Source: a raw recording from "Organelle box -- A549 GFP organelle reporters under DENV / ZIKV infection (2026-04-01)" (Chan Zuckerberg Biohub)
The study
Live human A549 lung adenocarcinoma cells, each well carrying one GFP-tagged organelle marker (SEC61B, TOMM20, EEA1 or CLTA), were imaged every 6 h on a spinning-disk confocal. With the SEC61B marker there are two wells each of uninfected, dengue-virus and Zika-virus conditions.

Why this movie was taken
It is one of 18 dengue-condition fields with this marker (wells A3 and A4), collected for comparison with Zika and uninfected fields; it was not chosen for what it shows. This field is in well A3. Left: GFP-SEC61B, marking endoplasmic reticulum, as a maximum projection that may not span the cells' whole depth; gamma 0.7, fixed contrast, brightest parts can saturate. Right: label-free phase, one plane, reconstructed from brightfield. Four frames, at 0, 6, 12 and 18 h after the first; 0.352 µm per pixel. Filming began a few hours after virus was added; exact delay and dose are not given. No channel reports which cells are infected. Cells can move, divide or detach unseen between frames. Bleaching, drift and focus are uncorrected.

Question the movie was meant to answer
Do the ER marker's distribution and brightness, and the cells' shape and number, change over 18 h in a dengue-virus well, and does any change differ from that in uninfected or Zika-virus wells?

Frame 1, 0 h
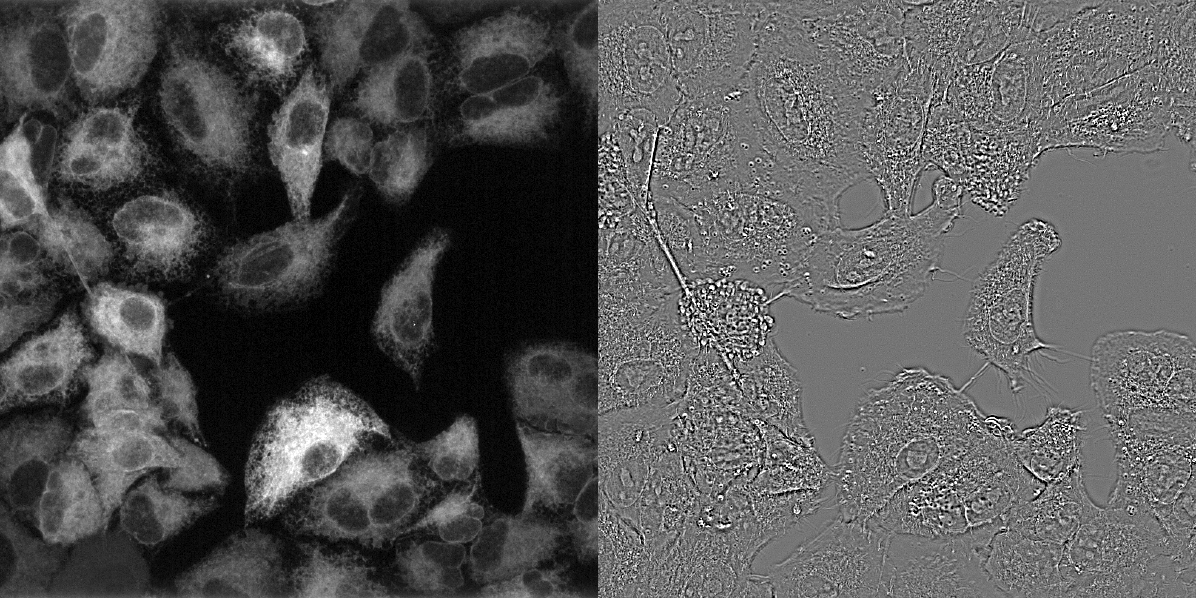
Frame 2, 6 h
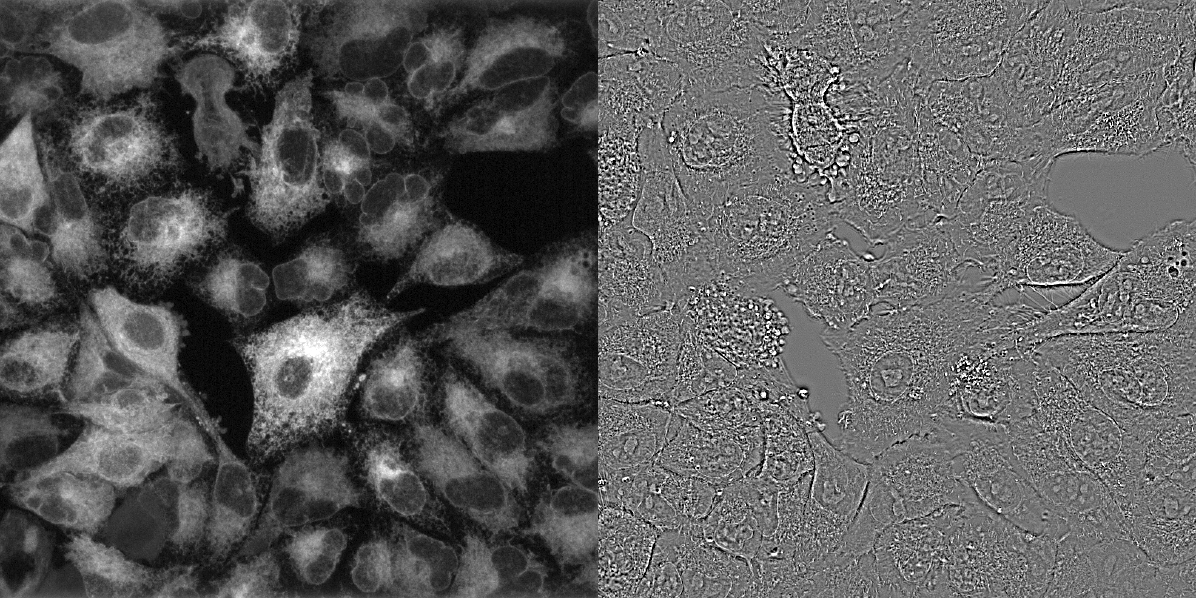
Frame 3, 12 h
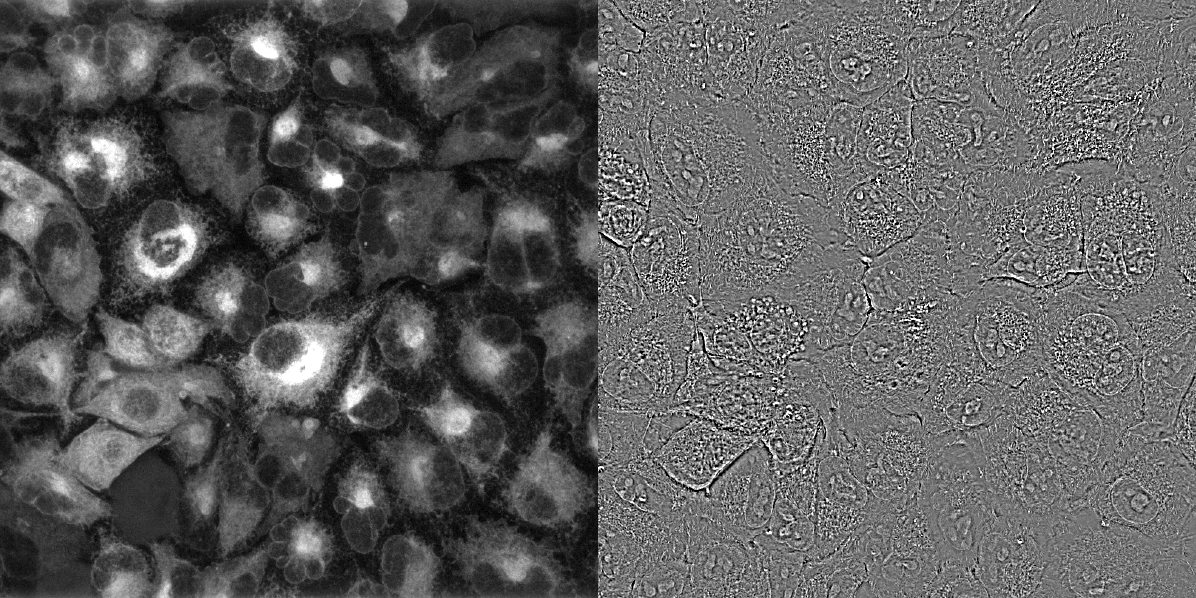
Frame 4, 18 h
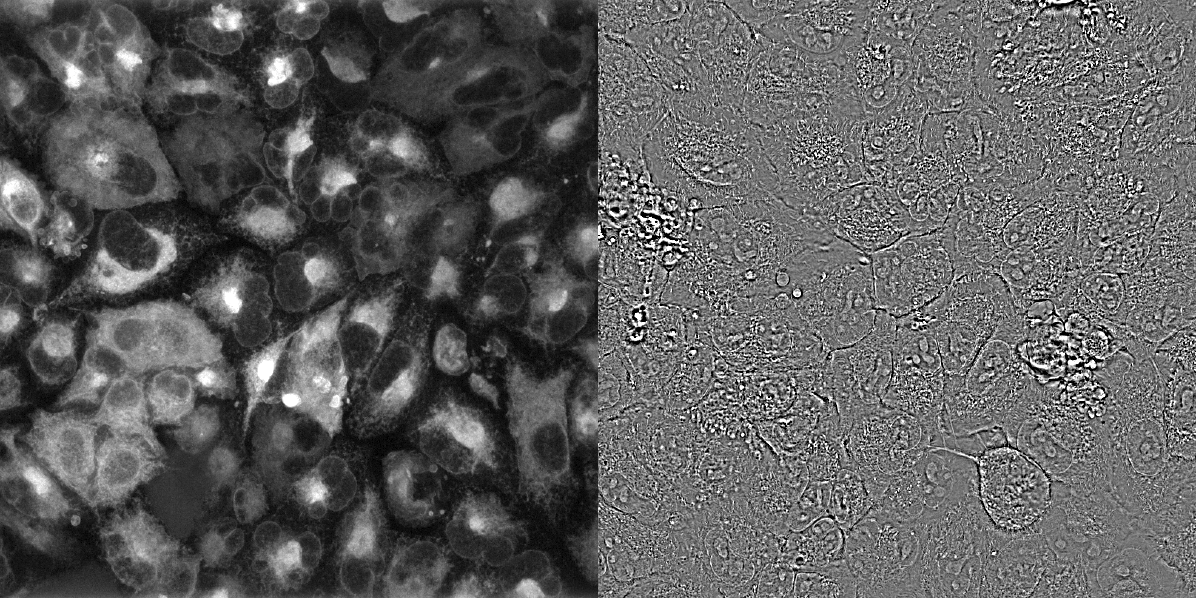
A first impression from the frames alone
A mirror-image cell pair compacts its ER on the side already chosen at 6 h. Frames show: at 6 h two neighbours have their nuclei turned toward each other and a diffuse SEC61B haze on the outer sides. A pair with the same geometry at nearly the same place has compact masses on those outer sides at 12 h, and brighter, sharper ones at 18 h. Inference: if these are the same cells, the mass condenses at an existing polarity site, perhaps the centrosome/Golgi pole, and is not built at a random place. The mirror symmetry suggests sister cells that inherited opposite polarity and perhaps the same infection state. The notes treat the haze and the masses as population stages; this pair may link them in single cells.

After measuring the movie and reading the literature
Mirror cell pair condenses ER on outer sides
In a dengue-virus well, two neighbouring cells that may have come from one division packed their ER into a dense lump on the side where it was already thicker six hours earlier, but close pairs in uninfected wells face outward the same way (6 of 8) and uninfected cells kept their ER-rich side about as often (7 of 12, against 13 of 19), so only the packing looks virus-related, and that is already known.

What could not be tested comes first. No channel shows infection, centrosome or Golgi, and the division was not filmed. Whether sisters condense together more than neighbours do cannot be resolved at 6 h steps with one pair. The test that could be run, against uninfected cells, came out against a special site.

The pair is real. At 6 h two lobed nuclei face each other with diffuse ER on the outer sides; at 12 and 18 h a dense mass lies there. Directions at 6 and 12 h differ by 1° and 13°, or 12° and 16° on average with jittered clicks. The bright area roughly halves by 12 h and shrinks no further; only the left mass brightens at 18 h, partly saturated, and its outward alignment falls to 0.48. One larger cell occupies the gap at 0 h, so a division is likely but inferred.

The mirror arrangement is not particular to the dengue well. Among mutual-nearest pairs at 6 h, both ERs point outward in 6 of 8 uninfected pairs, against 0.9 expected from random directions, and in 2 of 3 in the main movie. One uninfected field gives 5 of 5 and the other only 1 of 3, and nuclei in contact leave little room for ER between them, so this shows a common geometry, not sisterhood. Dense juxtanuclear masses, in contrast, become common in all 3 dengue fields and neither of 2 uninfected fields; the Zika field has few.

Does the earlier haze predict the mass? In 13 of 19 dengue-well cells the side stays within 45° (p=0.005), or 11 of 17 without this pair (p=0.03); 5 of 19 differ by more than 90°. But 7 of 12 uninfected cells, which form no mass, also keep their side (p=0.37 for a difference). Matching was by eye, unblinded, and favoured cells that kept their look. The samples cannot show equality, but they give no reason to invoke a predetermined site: the mass may simply form in whatever cytoplasm lies beside an off-centre nucleus.

A maximum projection can shift or merge structures in depth, and this pair was picked because it looks symmetrical. Neither would produce masses in dengue fields only, under the same projection and contrast.

The condensation is published: beside a dented nucleus, around centrosome and Golgi, for Zika with a similar dengue form (PMC8699624); by converging ER clusters in live cells (PMC10754076); and as rising perinuclear ER signal in live dengue-infected cells (PMC9640912). What is left is side-tracking in 19 cells and one probable sister pair, which does not rise above retained geometry. Imaging every few minutes with centrosome, Golgi and infection markers would decide.

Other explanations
A. A pre-existing centrosome/Golgi pole seeds the mass. For: PMC8699624 places the Zika viroplasm around centrosome and Golgi. Against: no marker here; 5 of 19 cells change side; in that paper a spherical viroplasm forms without either centre. About 0.4 as a contributing cause; cannot be separated from B here.
B. Geometry alone: an off-centre nucleus leaves one cytoplasmic side for any mass. For: 7 of 12 uninfected cells keep their side. Against: does not explain compaction; 12 cells cannot show equality. About 0.65 as sufficient for direction; overlaps A.
C. The pair are different cells at different times. For: 6 h gaps; other matched nuclei shift up to 46 px. Against: shift of 9-18 px from 6 to 12 h, similar lobed nuclei, pair kept. About 0.1.
D. Neighbours, not sisters. For: division unseen; outward geometry can arise from nuclear contact. Against: one cell in the gap at 0 h, two at 6 h. About 0.25.
E. Shared infection state inherited at division. For: both condense between 6 and 12 h. Against: dense masses become common in that interval, so one pair is uninformative. Cannot tell.
F. Projection, display, focus or excerpting artefact. A maximum projection hides depth, so a mass above or below the nucleus can be displaced or merged, and thicker cells can look brighter; the apparent area is a projected one. Saturation affects only the left mass at 18 h. Against: same contrast and projection in uninfected fields without such masses; phase shows the pair flat, not rounded. Choosing this pair because it looked symmetrical is an excerpting bias. About 0.03 for compaction; selection certainly contributes to how striking the pair looks.

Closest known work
PMC8699624 (opened in passages), the nearest: Zika condenses ER beside the nucleus into a viroplasm organised around centrosome and Golgi, with the nucleus bent into a bean shape; a similar toroid for dengue serotype 2, mature at 48 h. Same: juxtanuclear condensation, dented nucleus. Differs: mostly fixed SNB19 cells; the passages read do not follow the side in single cells over hours or compare sisters.
PMC10754076 (opened in passages): live Zika-infected HeLa cells gather ER by growth, merging and directed movement of clusters into a perinuclear main compartment, insensitive to nocodazole; dengue also replicates in perinuclear compartments (its Figure S2, by text). Differs: multi-site origin, no sisters in passages read.
PMC9640912 (opened in passages): live dengue-infected U2OS cells gain perinuclear ER signal over 20 h, uninfected do not. Differs: no direction or lineage.
PMC8834581 (opened in passages): review of Golgi and centrosome through the cell cycle; background only.
PMC11915877, PMC6418128, PMC6039982 (not opened): JEV NS1 and ER concentration; sister or pedigree correlations.
Left as new: only single-cell side tracking and mirror placement in one probable sister pair, neither shown to be virus-specific.

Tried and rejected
Phase correlation for registration gave large inconsistent shifts in both channels, so no drift correction was made and cells were matched by eye. Fraction of bright pixels (>=200) as a mass measure is confounded by bright expressers (0.81% at 0 h in the main movie); from 6 to 12 h it rises clearly in the three dengue movies (0.58 to 1.58, 0.05 to 0.46, 1.07 to 2.01%), and it stays at or below 0.13% in the other three. Shared onset of sisters versus neighbours could not be tested at 6 h steps. Cells with rosette nuclei or ambiguous identity were left out, which inflates persistence; six included dengue-well identities (main B; other3 b, c; other2 l, n, o) are uncertain, and some uninfected ones too. Mirror pairs in a check were picked by eye; a check replaces that with mutual-nearest pairs, though from the 49 cells whose ER side I could click.

